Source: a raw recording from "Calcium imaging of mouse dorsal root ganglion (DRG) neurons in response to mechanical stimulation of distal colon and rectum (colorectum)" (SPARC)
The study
The authors remove mouse colorectum with its spinal nerves and T12 to S1 DRGs attached, keep them in warm Krebs solution, and image sensory neurons while applying mechanical and then chemical stimuli to the colorectum, to learn which neurons in which ganglia respond.

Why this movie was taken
It is one of many recordings, collected ganglion by ganglion and not picked for what it shows. This is the L5 DRG of a 17.5-week female, zymosan group. VGLUT2 neurons express the calcium sensor GCaMP6f (brighter when calcium rises); widefield. The stimulus, read from the file name, is probably graded distension, 15 to 60 mmHg; onset times are not recorded. Top: fluorescence, reduced in size. Bottom: same field, aligned, each spot's rise over its baseline relative to its surroundings (black none, white 4%), lightly smoothed in space and time. It hides field-wide changes; focus shifts, movement, debris or dust can light it up. 175 frames, one in 12 kept, over about 35 s (timed from other recordings), so brief events can be missed. Scale not recorded. Only a small share of the neurons serve the colon.

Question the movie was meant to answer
Do any cells in this ganglion change their calcium signal during the recording, and if so where and when?

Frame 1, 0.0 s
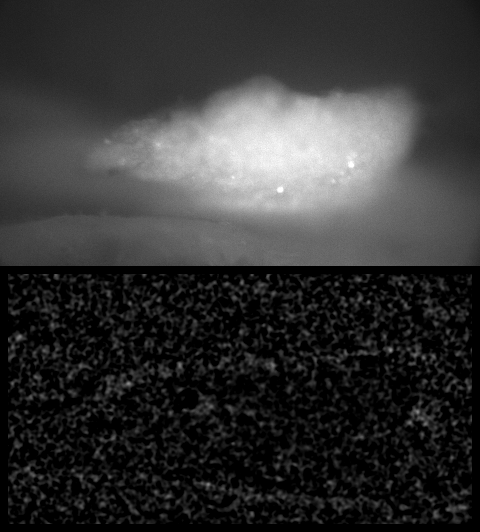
This L5 ganglion houses the cell bodies of sensory neurons, each wrapped by satellite glia and sending one branched axon both to the periphery and to the spinal cord. VGLUT2 marks glutamatergic neurons, which include most DRG sensory neurons, so GCaMP6f should report on many cell types, few of them serving the colon. In an earlier study of the same kind of preparation, only 7 of 791 lumbosacral colorectal afferents lay in L5, against about 91% in L6, and all seven were high-threshold muscular afferents (PMC6513768). Distension would stretch endings in the gut wall and open mechanically gated channels there; spikes would then travel to the ganglion, invade the soma and open voltage-gated calcium channels, giving a rise that usually fades within one to two seconds after firing stops (PMC6513768). Zymosan is used to inflame or sensitise this pathway, and graded pressure could separate low- from high-threshold afferents.

For now the neurons appear to be at rest. The ganglion glows diffusely, summed from many cells at different depths, and no soma-sized spot stands out from the speckle in the change map. A few compact bright bodies along the ganglion's lower margin show no matching rise, so their brightness is probably strong expression, chronically high calcium in damaged cells, or autofluorescence, rather than firing. Faint patches near the ganglion's edges could be slight movement.

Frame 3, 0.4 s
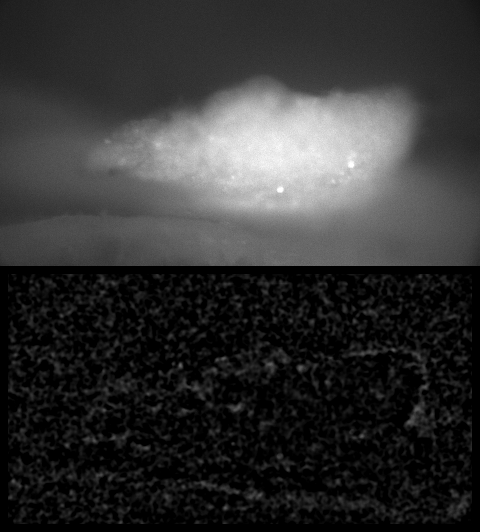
The neurons still show no detectable firing: no soma-sized spot rises and holds above the speckle, and the compact bright bodies along the lower margin keep their brightness without a clear matching rise. With few colonic afferents expected in L5, and distension perhaps not yet begun, this silence says little about whether any cell here can respond.

What does emerge is a thin, faint rise tracing the ganglion's upper edge and far end, together with a similar line along the border of the neighbouring tissue. Calcium entry during spiking should fill individual round somata, not follow the outlines of two separate tissues, so the preparation has probably shifted or changed focus slightly. This strengthens the earlier suspicion that the edge patches are movement. Its cause is unknown; bath flow or a tug transmitted through the attached nerves are possibilities. The overall fading of the speckle probably reflects time smoothing, not falling calcium.

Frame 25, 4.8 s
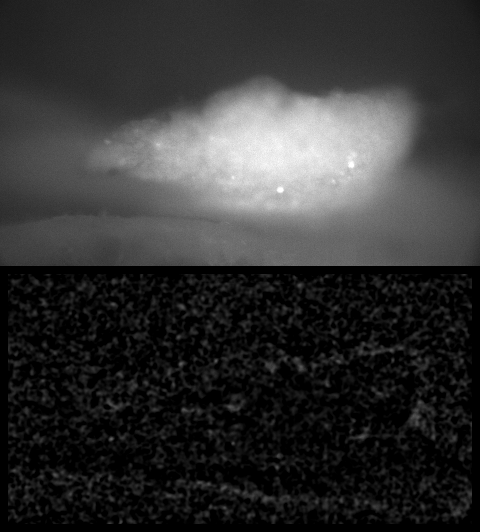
The neurons still give no convincing sign of firing: between 0.4 and 4.8 s no round, soma-sized rise appears and decays, and the compact bright bodies hold steady. The one distinct change lies inside the ganglion, toward its tapered end. Near 1.2 s a patch loses signal relative to its surroundings, with crescents of relative gain beside it. It recovers by 1.8 s, returns more weakly in the same place near 2.6 s, and is gone by 3.4 s.

Spiking should do the reverse, filling a soma with calcium and brightening its centre, while a resting neuron has little calcium to lose. Probably something briefly shaded this spot or the tissue shifted locally; the crescents would follow from comparison with the dimmed patch. The ganglion's outlines keep flickering, which supports slight movement. Whether distension has begun cannot be told.

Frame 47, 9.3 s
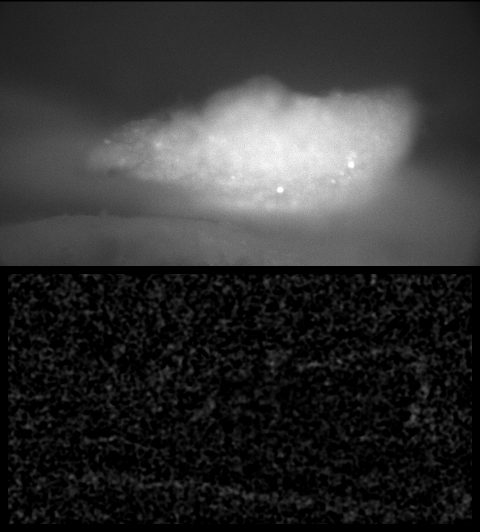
The ganglion makes its first clear move, while its neurons still show no convincing firing. At 5.6 to 5.8 s the whole preparation steps sideways by roughly a quarter of a soma's width, stays there while creeping partly back, and is still displaced at 9.3 s. Pressure held in the colorectum could tug the ganglion through the attached nerves like this, so a first distension step may have begun; bath flow cannot be excluded from one event. If it is a low first pressure, silence is what high-threshold afferents would give.

A weak patch of relative gain appears from about 5.2 to 5.6 s inside the ganglion, where its tapered part meets the bulk, just as the move starts. It has almost gone by 6.2 s, returns smaller at 7.0 s beside an area of relative loss, then changes position and shape through 7.8 and 8.4 s, leaving only a faint trace by 9.3 s. A spiking soma would brighten in one fixed, rounded place, perhaps blurred if it lay deep. The wandering, the paired loss and the timing fit tissue movement or shading better.

The compact bodies near the far lower margin look slightly crisper than at 4.8 s without a matching rise, suggesting a small focus change rather than calcium entry. Gain along the ganglion's far end also keeps changing form, consistent with motion.

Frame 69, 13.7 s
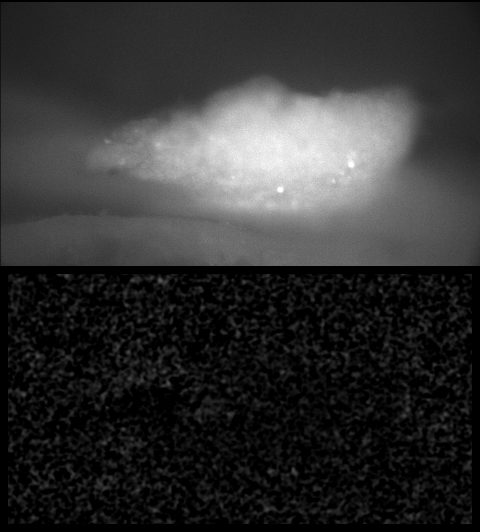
The preparation is displaced a second time, and the neurons again stay silent. It returns to its starting position at about 10.4 s, then steps away again at 12.0 s by a similar small amount and is still held there at 13.7 s. Two held shifts, with onsets about six seconds apart, look like pressure steps pulling on the nerves; in earlier work on this kind of preparation, distension was given as 5-second steps of 15, 30, 45 and 60 mmHg (PMC6513768). These are therefore probably the first two steps, although no pressure trace confirms it. No soma brightens with either.

At 11.7 to 12.3 s, where the tapered part meets the bulk, a patch of relative gain appears again. By 12.9 s it has weakened and shifted, and by 13.7 s only a faint haze remains beside a broader area of relative loss. Like the patch near 5.6 s, it forms as the preparation starts to move. It is oblique, several times wider than the compact bodies, flanked by loss and not fixed, so shifting tissue or shading remains likelier than a deep neuron firing in bursts.

The far end and the neighbouring tissue's border show gain at 10.7 to 11.5 s, while the tissue is back at its starting position, then fade. The compact bodies stay steady.

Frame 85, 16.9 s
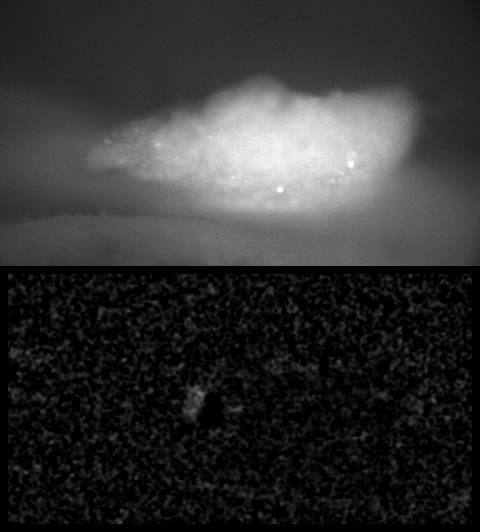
The second displacement is held until about 16.7 s and then released, and no neuron follows it. With the tissue back at its starting position by 16.9 s, the shift has lasted close to five seconds, as a pressure step would. Neither shift so far has recruited a detectable soma, which is expected if the few colonic neurons in L5 have high thresholds, and equally if none lies in view.

The recurring disturbance where the tapered part meets the bulk now looks even less like a cell. A faint oblique patch of relative gain flickers there at 13.9 to 14.3 s, again at about 14.9 s and weakly at 15.9 and 16.3 s. As the preparation moves back, between 16.5 and 16.9 s, stronger gain appears slightly nearer the tapered end, while a sharp patch of relative loss occupies roughly the spot that had been gaining.

A neuron firing in bursts should brighten the same soma each time and relax toward baseline, not trade gain for deep loss within about half a second. The coincidence with the return shift points to tissue displacement, or shading fixed elsewhere in the light path, although a small response hidden beneath it cannot be excluded. The compact bodies show no matching rise, and no other soma joins in.

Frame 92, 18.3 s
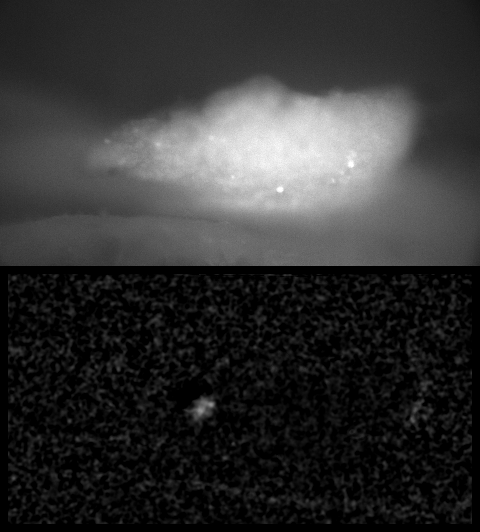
The neurons probably remain silent in this pause between displacements, although one patch now looks more cell-like than before. The preparation sits at its starting position throughout. Where the tapered part meets the bulk, the loss and gain seen at 16.9 s fade by 17.3 s. A new patch then emerges at 17.9 s, strengthens by 18.1 s and holds its place at 18.3 s, overlapping the region between the earlier gain and loss. A spiking soma would brighten quickly and stay fixed like this as GCaMP6f binds incoming calcium.

Against that, the patch is irregular, several times wider than the compact bodies, and bordered by a new area of loss. Similar patches formed in nearly this place around 5.6 and 11.9 s, each as the preparation began to move, so this one probably reports small motion too. The ganglion's far end and the neighbouring tissue's border show gain from about 17.7 to 18.1 s, much as they did in the previous pause. Displacement or shading therefore remains likelier. Steady position followed by smooth decay would favour a neuron; renewed swapping of gain and loss would not. No other soma joins in.

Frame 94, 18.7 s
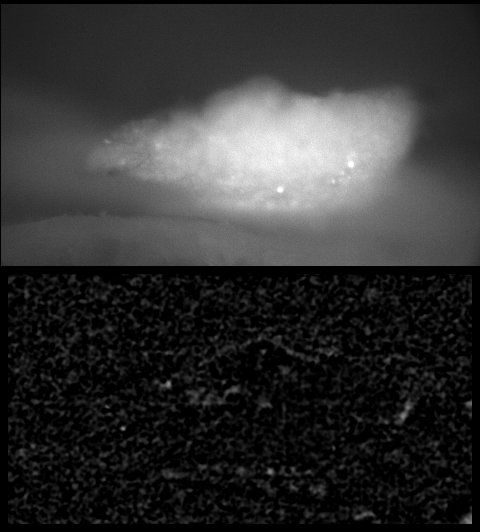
The preparation is displaced a third time, and farther than before, while no neuron can yet be separated from the movement. Between 18.3 and 18.5 s it steps over by more than half a soma's width, about twice the earlier shifts. Three shifts at intervals of about six seconds, with the newest larger, suggest graded distension pulling through the nerves rather than bath flow; this is probably the third pressure step, although that is inferred, not recorded.

The candidate from 18.3 s does not end as a soma should. The patch where the tapered part meets the bulk keeps its place but dims slightly at 18.5 s. By 18.7 s it has broken into a faint, uneven strip reaching toward the bulk. Calcium clearing from one neuron would leave the same rounded spot fading in place, and the breakup coincides with the step, so movement explains it.

As the image is realigned, gain grows along the ganglion's upper outline and far end and the neighbouring tissue's border. Fine bright points in the ganglion also change crispness, so the few small spots of gain are probably tissue moving or refocusing, not several neurons firing together.

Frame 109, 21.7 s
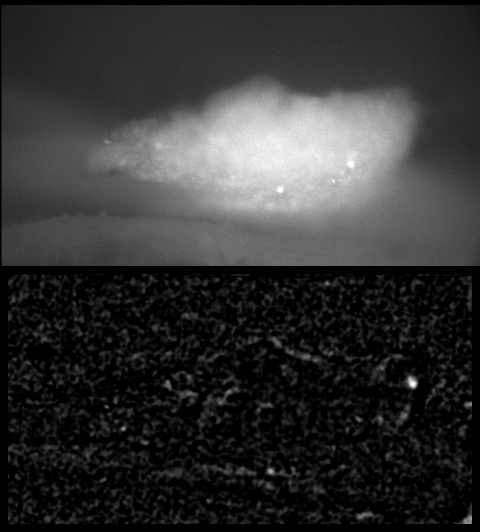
One neuron at the ganglion's far end may now be firing, the best candidate so far. A faint rounded gain appears there at about 20.9 to 21.1 s, becomes compact by 21.3 s and much brighter in the same place by 21.7 s, about 5% above its surroundings. A rise over about half a second in one fixed spot fits GCaMP6f reporting calcium entry during repeated spiking. The preparation has been held steady in its third displaced position since about 19.5 s, so the shift itself did not light this spot. It still lies on the border that has flickered with movement, so drifting debris could mimic it; fading in place over the next second or so would favour a neuron.

If the held displacement is a noxious pressure step, this cell starts about two and a half seconds into it and stayed silent in the two smaller ones. A high-threshold afferent could do this, but so late a start is not a clear lock to the stimulus.

Relative loss surrounds the spot, but comparison with surroundings can produce such a halo, so I gave flanking loss too much weight against earlier candidates. Where the tapered part meets the bulk, a rounder patch appears only at 20.7 s and is gone by 21.3 s, too brief to identify. Other cells do not clearly join in.

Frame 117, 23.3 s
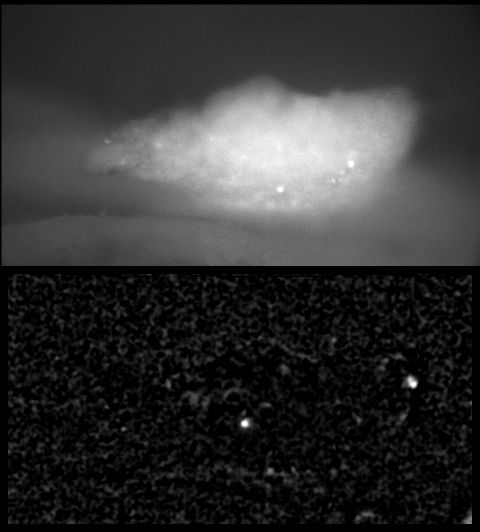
One neuron deep inside the ganglion's outline, in the bulk near the tapered part, now gives the strongest evidence of firing so far. A faint spot appears at 22.3 to 22.5 s, grows in the same place at 22.7 s, and is bright by 23.1 s, reaching about 6% above its surroundings at 23.3 s. This compact, round rise over about a second fits GCaMP6f binding calcium that enters one soma during a train of spikes. It lies away from the borders, and it begins with the preparation held steady, so movement explains it poorly. Some small bodies near the far lower margin look crisper, so refocusing, or debris, is not fully excluded.

The far-end candidate stays bright in place for over 1.5 s, becoming broader and uneven by 23.3 s. It has not shown the fade I expected; continued firing would explain that, but so would debris.

The far-end cell leads by about one and a half seconds. Both begin late in the third held displacement, roughly two and a half and four seconds after it started, and neither answered the smaller ones. A high threshold could account for the silence, but it does not by itself explain such delays, and spontaneous firing would look the same. A colonic origin is not shown.

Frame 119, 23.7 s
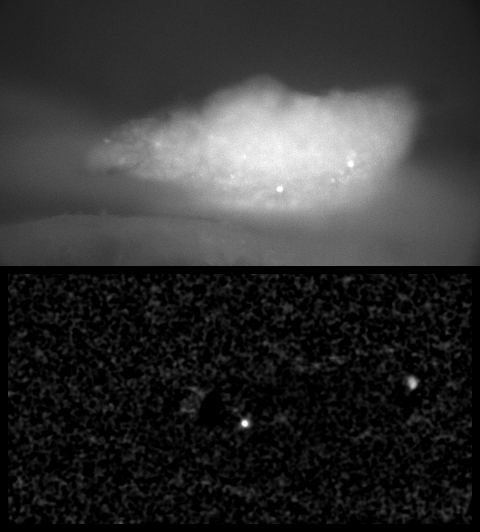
The preparation springs back to its starting position, and the neuron in the bulk near the tapered part probably continues to fire. The third displacement ends between 23.3 and 23.7 s, about five seconds after it began. The neuron's round signal stays in place through this, and a matching small bright point can be made out in the fluorescence itself. Movement and refocusing are therefore weak explanations. If the shift marks a pressure step, the gut has just been released, yet this cell does not stop, so it is not simply following the pressure; an afterdischarge or firing unrelated to the gut are both possible. The spot is at or near the map's white limit, so smaller ups and downs could be hidden there.

The far-end candidate also survives the return, so a displaced edge cannot account for it, but it dims clearly. Less firing after release would look like this, and so would a contribution from movement.

Between the tapered part and the bulk, a diffuse gain returns at 23.5 s, then weakens as a dark area of relative loss sharpens beside it. The same loss followed the previous return near 16.9 s, so it is probably tissue displacement or shading, not a third neuron.

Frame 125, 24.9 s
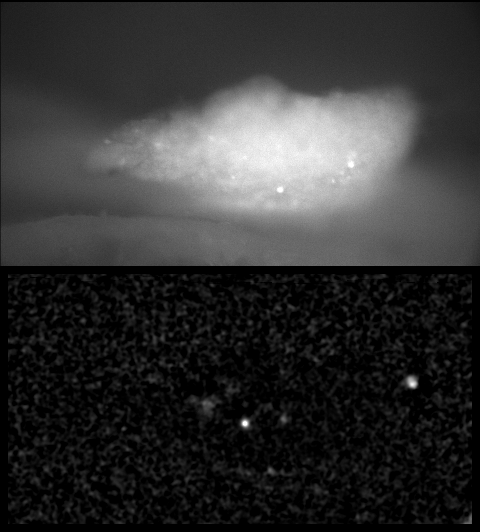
A third neuron may have fired briefly in the bulk, close to the bright one and on its side away from the tapered end. Its small round signal starts at about 23.7 s, is clear by 24.1 s, peaks around 24.3 to 24.5 s at roughly 2.5% above its surroundings, then fades in place by 24.9 s. That is the course expected when a short burst of spikes admits calcium that GCaMP6f binds and the cell then clears. The preparation is back at its starting position, where no such spot was seen earlier, so refocusing is less likely, though the rise is weak. It fires in the pause after the third displacement, not during it, so it does not behave as an afferent driven directly by held pressure.

The bright neuron stays near the map's limit, about two seconds after becoming bright. GCaMP6f would have faded noticeably in this pause had spiking stopped, so firing probably continues without the displacement. The far-end candidate is still fixed after more than three seconds; it stays dimmer through the pause and brightens slightly at 24.9 s, as the tissue begins to move again.

At the tapered junction, relative loss fades and diffuse gain returns at 24.9 s, again probably movement or shading.

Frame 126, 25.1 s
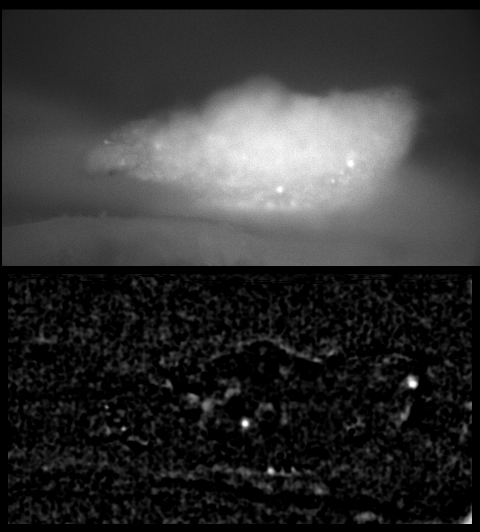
The preparation is displaced a fourth time, by far the most, and the map now mostly reports that movement rather than fresh firing. Between 24.9 and 25.1 s it jumps by more than a soma's width, about twice the third shift. Four onsets some six seconds apart, growing overall in size, match a graded distension series well, so this is probably the highest pressure, 60 mmHg. Gain appears together along the ganglion's upper outline, the lower part of its far end and its lower margin. Small bodies along the lower margin sharpen while fine points in the bulk blur, so focus has also changed. The row of small gains on that margin, one already faint at 24.9 s, is therefore probably refocused cells, not several neurons recruited together.

The bright neuron keeps its round shape, place and near-limit signal through this, without an added rise. It was already strongly active, so a further response could be hard to see, but nothing here shows that the step drives it. The far-end candidate brightens again as the tissue moves, which could be renewed firing or the border gain around it. The third neuron's spot has dissolved into a faint streak; movement now obscures the end of its decay.

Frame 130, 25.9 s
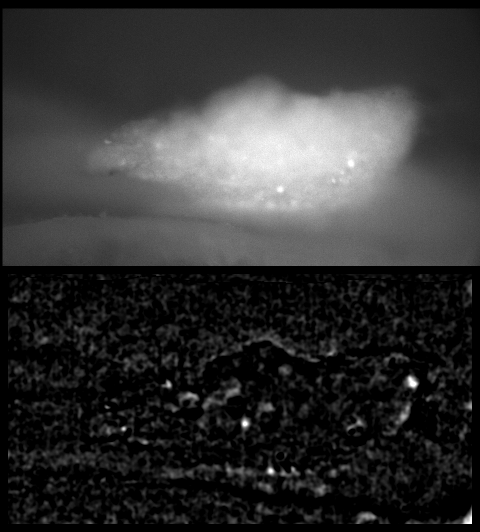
The neurons add no convincing new firing under what is probably the highest pressure. The bright neuron in the bulk keeps its round signal in place, now almost three seconds after it became bright, at between 5 and 6% above its surroundings in the fluorescence, no higher than in the pause. Continued spiking, with calcium entry nearly matching clearance, still explains this best. The far-end candidate also stays put, brighter than in the pause, while the gain on the border below it persists and broadens. Renewed firing with pressure would fit, but movement could add to it.

The tissue is being held in its new position, since the outline gain persists. One long-bright compact body now carries a partial ring of gain, the other a dark centre with a faint rim; displaced or defocused bodies would look like this, and so would dust on the optics once the tissue has shifted. At the tapered junction, gain reshapes into crescents around deepening loss, again unlike a soma. The small spots on the lower margin and in the tapered end stay fixed, but they coincide with already bright bodies, so refocusing remains likelier than recruitment. A faint rounded patch in the upper bulk strengthens slightly, too weak to call a neuron.

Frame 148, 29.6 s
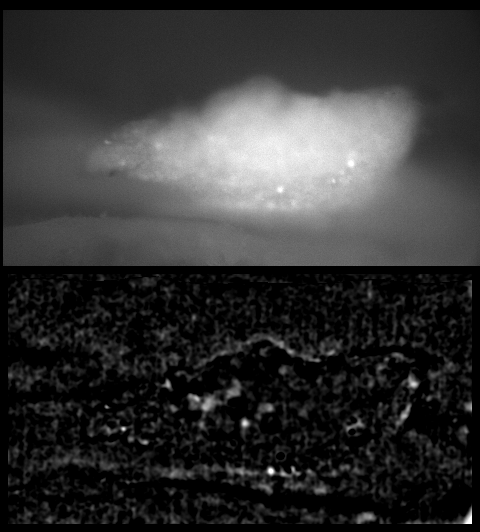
Firing in the bright neuron of the bulk is probably waning. Its round signal stays in place but is somewhat dimmer by 29.6 s, more than six seconds after it became bright. GCaMP6f usually fades within about a second or two once spiking stops, so a decline this slow would suit a train of spikes that is thinning out, as in an adapting afferent, with calcium clearance overtaking entry. The far-end candidate also shrinks and dims over these seconds, giving some of the in-place fade I wanted, though the gain on the border below it persists.

A gradual settling of tissue or focus could dim both. Against a uniform change, the small spots on the lower margin and in the tapered end hold steady, which fits refocused bodies better than bursting cells. The faint patch in the upper bulk weakens, so it remains unsupported as a neuron.

At the tapered junction, a crescent of gain lasts until 29.0 s, then abruptly reshapes into a neighbouring patch, again unlike a fixed soma. No new neuron clearly joins in.

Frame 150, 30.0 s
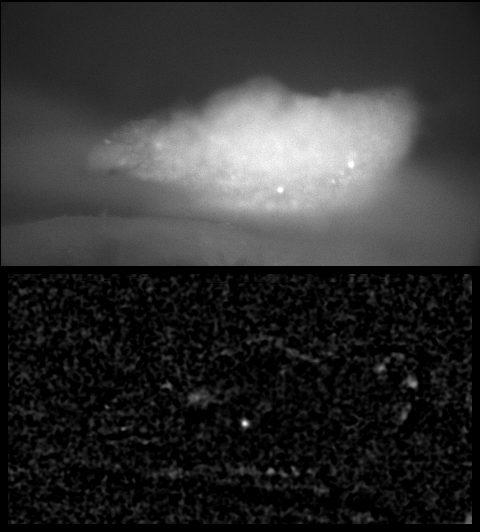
The bright neuron in the bulk is probably still firing, and the end of the fourth displacement provides a useful control. Between 29.8 and 30.0 s, about five seconds after it was pulled away, the preparation steps back most of the way toward its starting position. Gain along the ganglion's upper outline and lower margin collapses together, as do the rings around the long-bright bodies. The small margin spots lose most of their signal within about 0.2 s, while small bodies there blur in the fluorescence. That is too fast and too synchronous for calcium clearance in separate cells, so refocusing explains them.

The neuron stays round and fixed, about as bright just after the step as just before it, so its signal does not depend on the displaced position. It also does not rebound, so the slow dimming since about 27 s was probably a real fall in calcium rather than a focus effect.

The far-end candidate survives, though dimmer. Having also survived the previous return, it probably is a cell, with movement adding to its brightness while displaced. A faint patch beside it, toward the bulk, is too new to judge. The junction patch fades to a haze.

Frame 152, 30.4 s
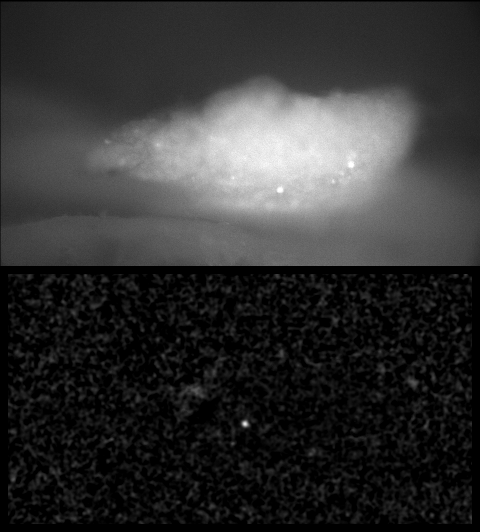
The bright neuron in the bulk may still be firing, now over seven seconds after its rise, and it is the only strong signal to outlast the preparation's return toward its earlier position. By 30.2 s the gain along the outlines and lower margin has gone, yet this soma stays round and fixed. It is somewhat dimmer by 30.4 s, so clearance may be starting to overtake entry, though one small dip cannot show that. Settled debris could also hold still. If the fourth shift was a pressure step, the gut has now been released.

The far-end candidate fades in place, still clear at 30.2 s but barely above the speckle at 30.4 s, and the faint patch beside it goes too. The spot outlasts the border gain, as calcium clearing from a soma might. It dimmed with the third return as well, and recovered with the fourth shift. Such behaviour would suit a cell that fires less when pressure is released, but movement brightening the spot could imitate it.

At the junction, relative loss deepens beside weak gain, as after the earlier returns, so movement or shading remains likely. No new neuron clearly joins in.

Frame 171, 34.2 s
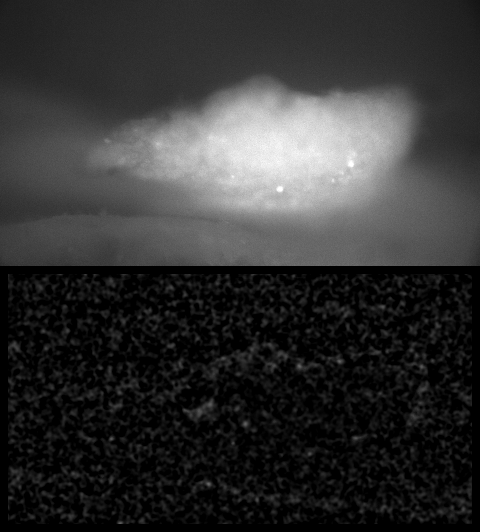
The bright neuron in the bulk is firing less, or has stopped, and is clearing its calcium. Its round signal fades in place from about 4.5% above its surroundings at 30.0 s to 3% by 31.6 s, 2% by about 32.8 s and roughly 1.5% at 34.2 s. The fade is steeper than the slow decline before 30 s, so it quickens close to the fourth return. Its time constant of between three and four seconds is longer than the one to two seconds in which GCaMP6f usually recovers in these somata (PMC6513768), so dwindling late spikes or a heavy calcium load probably stretch it. Settled debris, which I kept open at 30.4 s, should not fade so smoothly, although a slow focus drift could contribute while the tissue completes its return, by about 33.6 s.

The far-end candidate has faded, leaving only diffuse border gain. A weak, compact rise of about 1% appears from about 30 s between the two long-bright bodies and lingers; it is too small to call. At the junction, gain and loss still swap places between 31.0 and 34.2 s, consistent with movement or shading.

One neuron thus responds convincingly here. Release of distension may have helped end its firing, but its late start and its persistence through the previous pause argue against simple pressure following.

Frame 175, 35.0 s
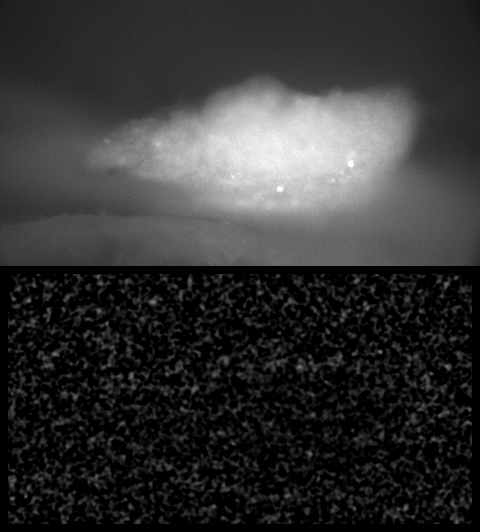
The neuron in the bulk has nearly, but probably not quite, finished clearing its calcium. Its faint trace lingers in place to about 34.8 s and is hard to tell from the map's speckle at 35.0 s, where less time smoothing is probably possible. Averaged over the soma, the fluorescence still sits about 1% above its resting level in the last second. Pumps and buffers are therefore still bringing its calcium down, and no second burst follows.

At the tapered junction, the gain strengthens briefly at 34.4 s, collapses to a thin strip by 34.6 s and is lost by 35.0 s. Losing shape within 0.2 s again fits movement or shading better than a soma emptying of calcium. Outline gain also fades.

Over the whole recording, one neuron gave a convincing, sustained response from about 22.3 s. The far-end spot is a probable second cell, and the brief third a possible one. The preparation was displaced four times for about five seconds each, probably by the pressure steps, so the first two steps passed without a detectable response. The active cells started late in the third step or just after it. Brief or deep responses could be missed, and the timing does not establish a distension response.

